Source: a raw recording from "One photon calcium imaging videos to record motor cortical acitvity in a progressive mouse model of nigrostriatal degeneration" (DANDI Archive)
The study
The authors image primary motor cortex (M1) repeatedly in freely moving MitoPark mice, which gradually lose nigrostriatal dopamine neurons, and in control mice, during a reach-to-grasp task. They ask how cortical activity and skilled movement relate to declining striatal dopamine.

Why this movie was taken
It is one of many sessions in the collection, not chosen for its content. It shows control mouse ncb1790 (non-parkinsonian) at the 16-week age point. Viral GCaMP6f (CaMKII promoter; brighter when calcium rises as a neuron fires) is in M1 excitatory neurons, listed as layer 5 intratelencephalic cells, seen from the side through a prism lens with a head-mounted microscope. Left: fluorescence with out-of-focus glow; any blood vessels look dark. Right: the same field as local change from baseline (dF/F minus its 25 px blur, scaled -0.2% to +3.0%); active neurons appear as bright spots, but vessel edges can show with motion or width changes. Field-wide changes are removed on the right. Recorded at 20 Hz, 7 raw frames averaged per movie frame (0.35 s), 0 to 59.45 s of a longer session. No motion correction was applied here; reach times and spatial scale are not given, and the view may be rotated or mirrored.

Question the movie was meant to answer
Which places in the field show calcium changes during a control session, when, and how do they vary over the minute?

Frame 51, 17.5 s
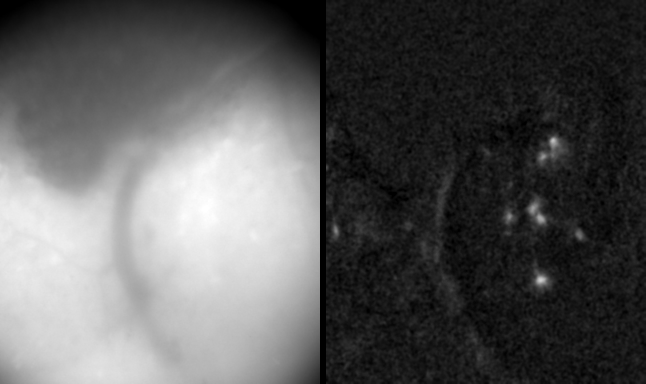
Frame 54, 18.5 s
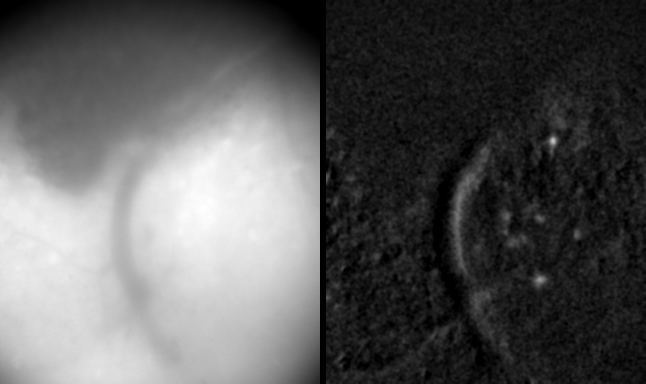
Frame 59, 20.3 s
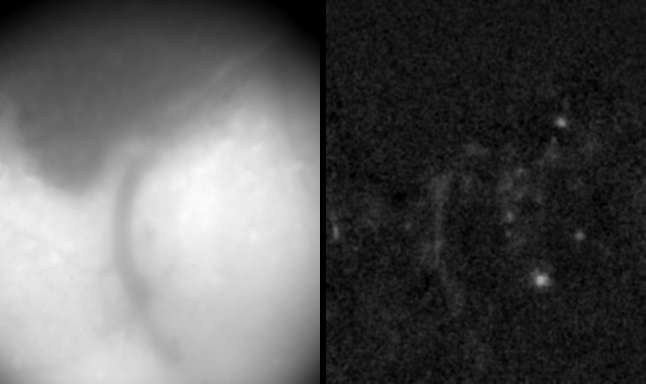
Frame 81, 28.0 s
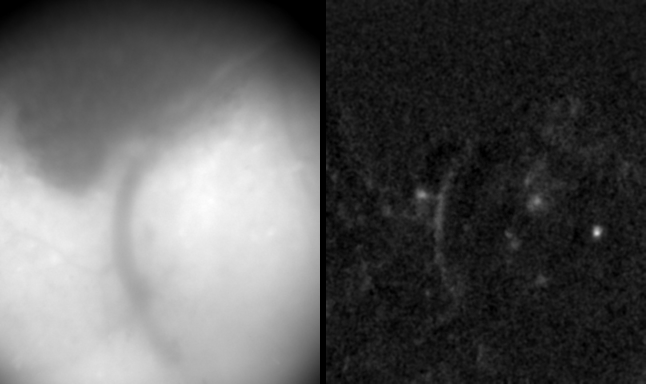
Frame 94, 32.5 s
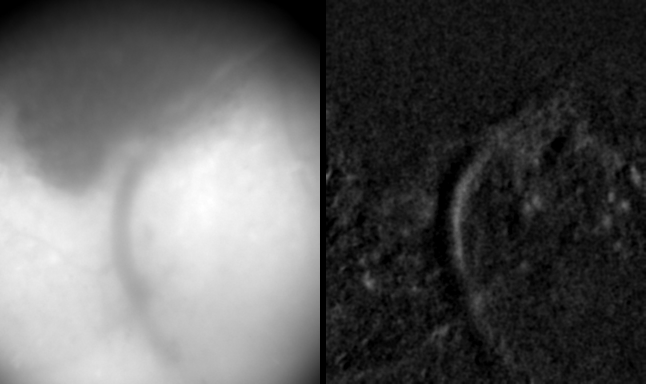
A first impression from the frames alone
The same three-cell core seems to be re-recruited in three episodes about 20 s apart. Seen: the 'close pair' plus vessel-side cell at 17.5 s, the 'central pair' and its fainter third neighbour at 38.8-42.3 s, and the trio at 57.7 s have nearly the same layout (two of the three already stand out at 56.0 s). The notes name these groups separately and do not link them. Relative brightness differs each time, so membership recurs while each cell's firing level varies. Inference: a small recurring ensemble of the kind attractor-like recurrent excitation or repeated movement-related drive could produce. The middle site's position differs slightly between episodes, so one member may be a neighbour.

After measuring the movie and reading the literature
One repeating trio is really different cells
In one minute of mouse motor cortex activity, three flashes that looked like the same three cells firing every 20 seconds were not: the first and last share the same spots, while the middle flash is dominated by neighbouring spots a few pixels away.

What counts against the first reader comes first. Of three named episodes, the second is dominated by different spots at two of three places; the events are not 20 s apart; and the trio did not recur in the one other movie where it could be tested. Three decisive tests could not be run on this clip: whole-session source extraction, whole-session ensemble statistics, and alignment to reaches.

The spots themselves are real, present in both the processed and the raw panel. The vessel-side and middle spots lie 25.9-28.3 px apart in 4 of 4 first-episode frames, 20.0-21.1 px in 5 of 5 frames from 35.7 to 38.9 s, and 25.5-26.2 px in 2 of 2 third-episode frames. These frames were not registered, and the middle-to-right gap stays at 12.6-15.2 px, so motion does not explain it. Templates learned on separate frames agree for the vessel-side spot (6 of 6 third-episode frames resemble the first; 5 of 5 frames from 102 to 111 resemble the second). For the middle spot, the second episode is again 5 of 5 but the third only 5 of 6, or 4 of 6 without blur subtraction. The split is not clean: both sets mix at 21-22 s, and first-set middle and right spots also flicker at 35.7 and 38.2 s.

A weaker recurrence survives. The right spot has 11 events; all three first-set spots overlap in 4, and the middle spot joins in 7. Joint activity exceeds circular shifts (10 frames against 0.5), but sites were chosen by eye. The middle spot never fires without the right one (8 of 8 events), so they may be one neuron; its faster decay argues otherwise. The trio may thus be two cells. The vessel-side trace also follows sideways motion somewhat (r=0.37).

Processing could contribute. Averaging seven frames hides order within 0.35 s. One-photon projection merges cells at different depths, the likely reason the layouts look alike. Blur and percentile subtraction can suppress weak signals, though the unblurred left panel gives the same spacing. Clipping hides detail at frames 112-123. A one-minute excerpt leaves few bouts.

Elsewhere, strong neighbouring triples exceed chance in 2 of 5 movies and strong pairs in 5 of 5, one narrowly. Movement drive and recurrent excitation are both untested.

The source paper, PMC13252005, compares IT correlation distributions only. The nearest known result, PMC13331482, already describes intermingled subpopulations in sensorimotor cortex. What remains is one field's example, and a caution: similar constellations in a dense one-photon field need not be the same cells.

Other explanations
1. Same cells, displaced by tissue motion (about 0.08). Against: the vessel-side-middle gap changes about 20% while middle-right stays 12.6-15.2 px; shifts were under 0.7 px in these frames.
2. Middle-1 and right are one source, such as two parts of one neuron, so set 1 would be two cells (about 0.4, compatible with the main explanation). For: 8/8 middle-1 events overlap right; amplitude ratio 0.47-0.91 in 15 joint frames; NMF joins them; residual SD 12.6 around a fixed slope is close to the injection error of 8-10 units. Against: middle-1 falls faster (0.15 vs 0.35 of peak at frame 54) and sits below the fixed-ratio line in weak or decaying frames, though the display's baseline subtraction could do that.
3. Motion or vessel artefact (about 0.03). Against: shifts are under 0.2 px at 51-52; no relation with motion for middle-1, middle-2, vessel-side-2 or right. For: vessel-side-1 follows x shift (r=0.37, above the rotation maximum 0.32), so part of it may be contaminated or movement-related.
4. Post hoc chance (about 0.2 for trio recurrence). Circular shifts argue against it; four bouts, by-eye sites and look-elsewhere argue for it.
5. Attractor-like recurrent excitation: untested, no evidence either way. Repeated movement drive: untested, no reach times.

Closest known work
PMC13331482 (passages opened), nearest: L2/3 subpopulations in mouse sensorimotor cortex during reach-to-grasp are salt-and-pepper intermingled. Same: neighbours with different activity. Differs: two-photon, trial-averaged, >39,000 cells, no minute-scale recurrence of a named small group.
PMC8376248 (passages opened): V1 L2/3 ensembles tracked over weeks, circular-shift surrogates, neurons shared between ensembles. Differs in area, layer and proper cell tracking.
PMC6757377 (passages opened): two co-active modules of L5 corticospinal cells in slices, no link of synchrony to distance.
PMC10601372 (passages opened): M1 L5a IT cells stably encode skilled movement.
PMC13252005 (passages opened): source paper, IT correlation distributions only.
PMC7384547, PMC8815790 (not opened): curation and unmixing of neighbouring sources.
Left as new: only this one-field example; no new principle.

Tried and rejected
- Registration by phase_cross_correlation failed on an argument; FFT cross-correlation used instead, checked on a known shift.
- Automated detection merged middle-1 with middle-2, so hand-set templates were needed.
- Motion as driver: not for middle-1, middle-2, vessel-side-2 or right; vessel-side-1 is positive and a lower spot negative with x shift.
- Crosstalk: 120 units injected at right give 1 at middle-1; the largest leak is about 20 (middle-1 to middle-2).
- Regular 20 s spacing: rejected.
- Recurrence at 18 weeks: fields align (mean-image r 0.89, activity-map r 0.53 peaking at zero offset); trio not co-active.
- Fixed amplitude ratio between middle-1 and right: neither clearly holds nor fails.
- Look-elsewhere over triples: mixed, 2 of 5 other movies above the null.

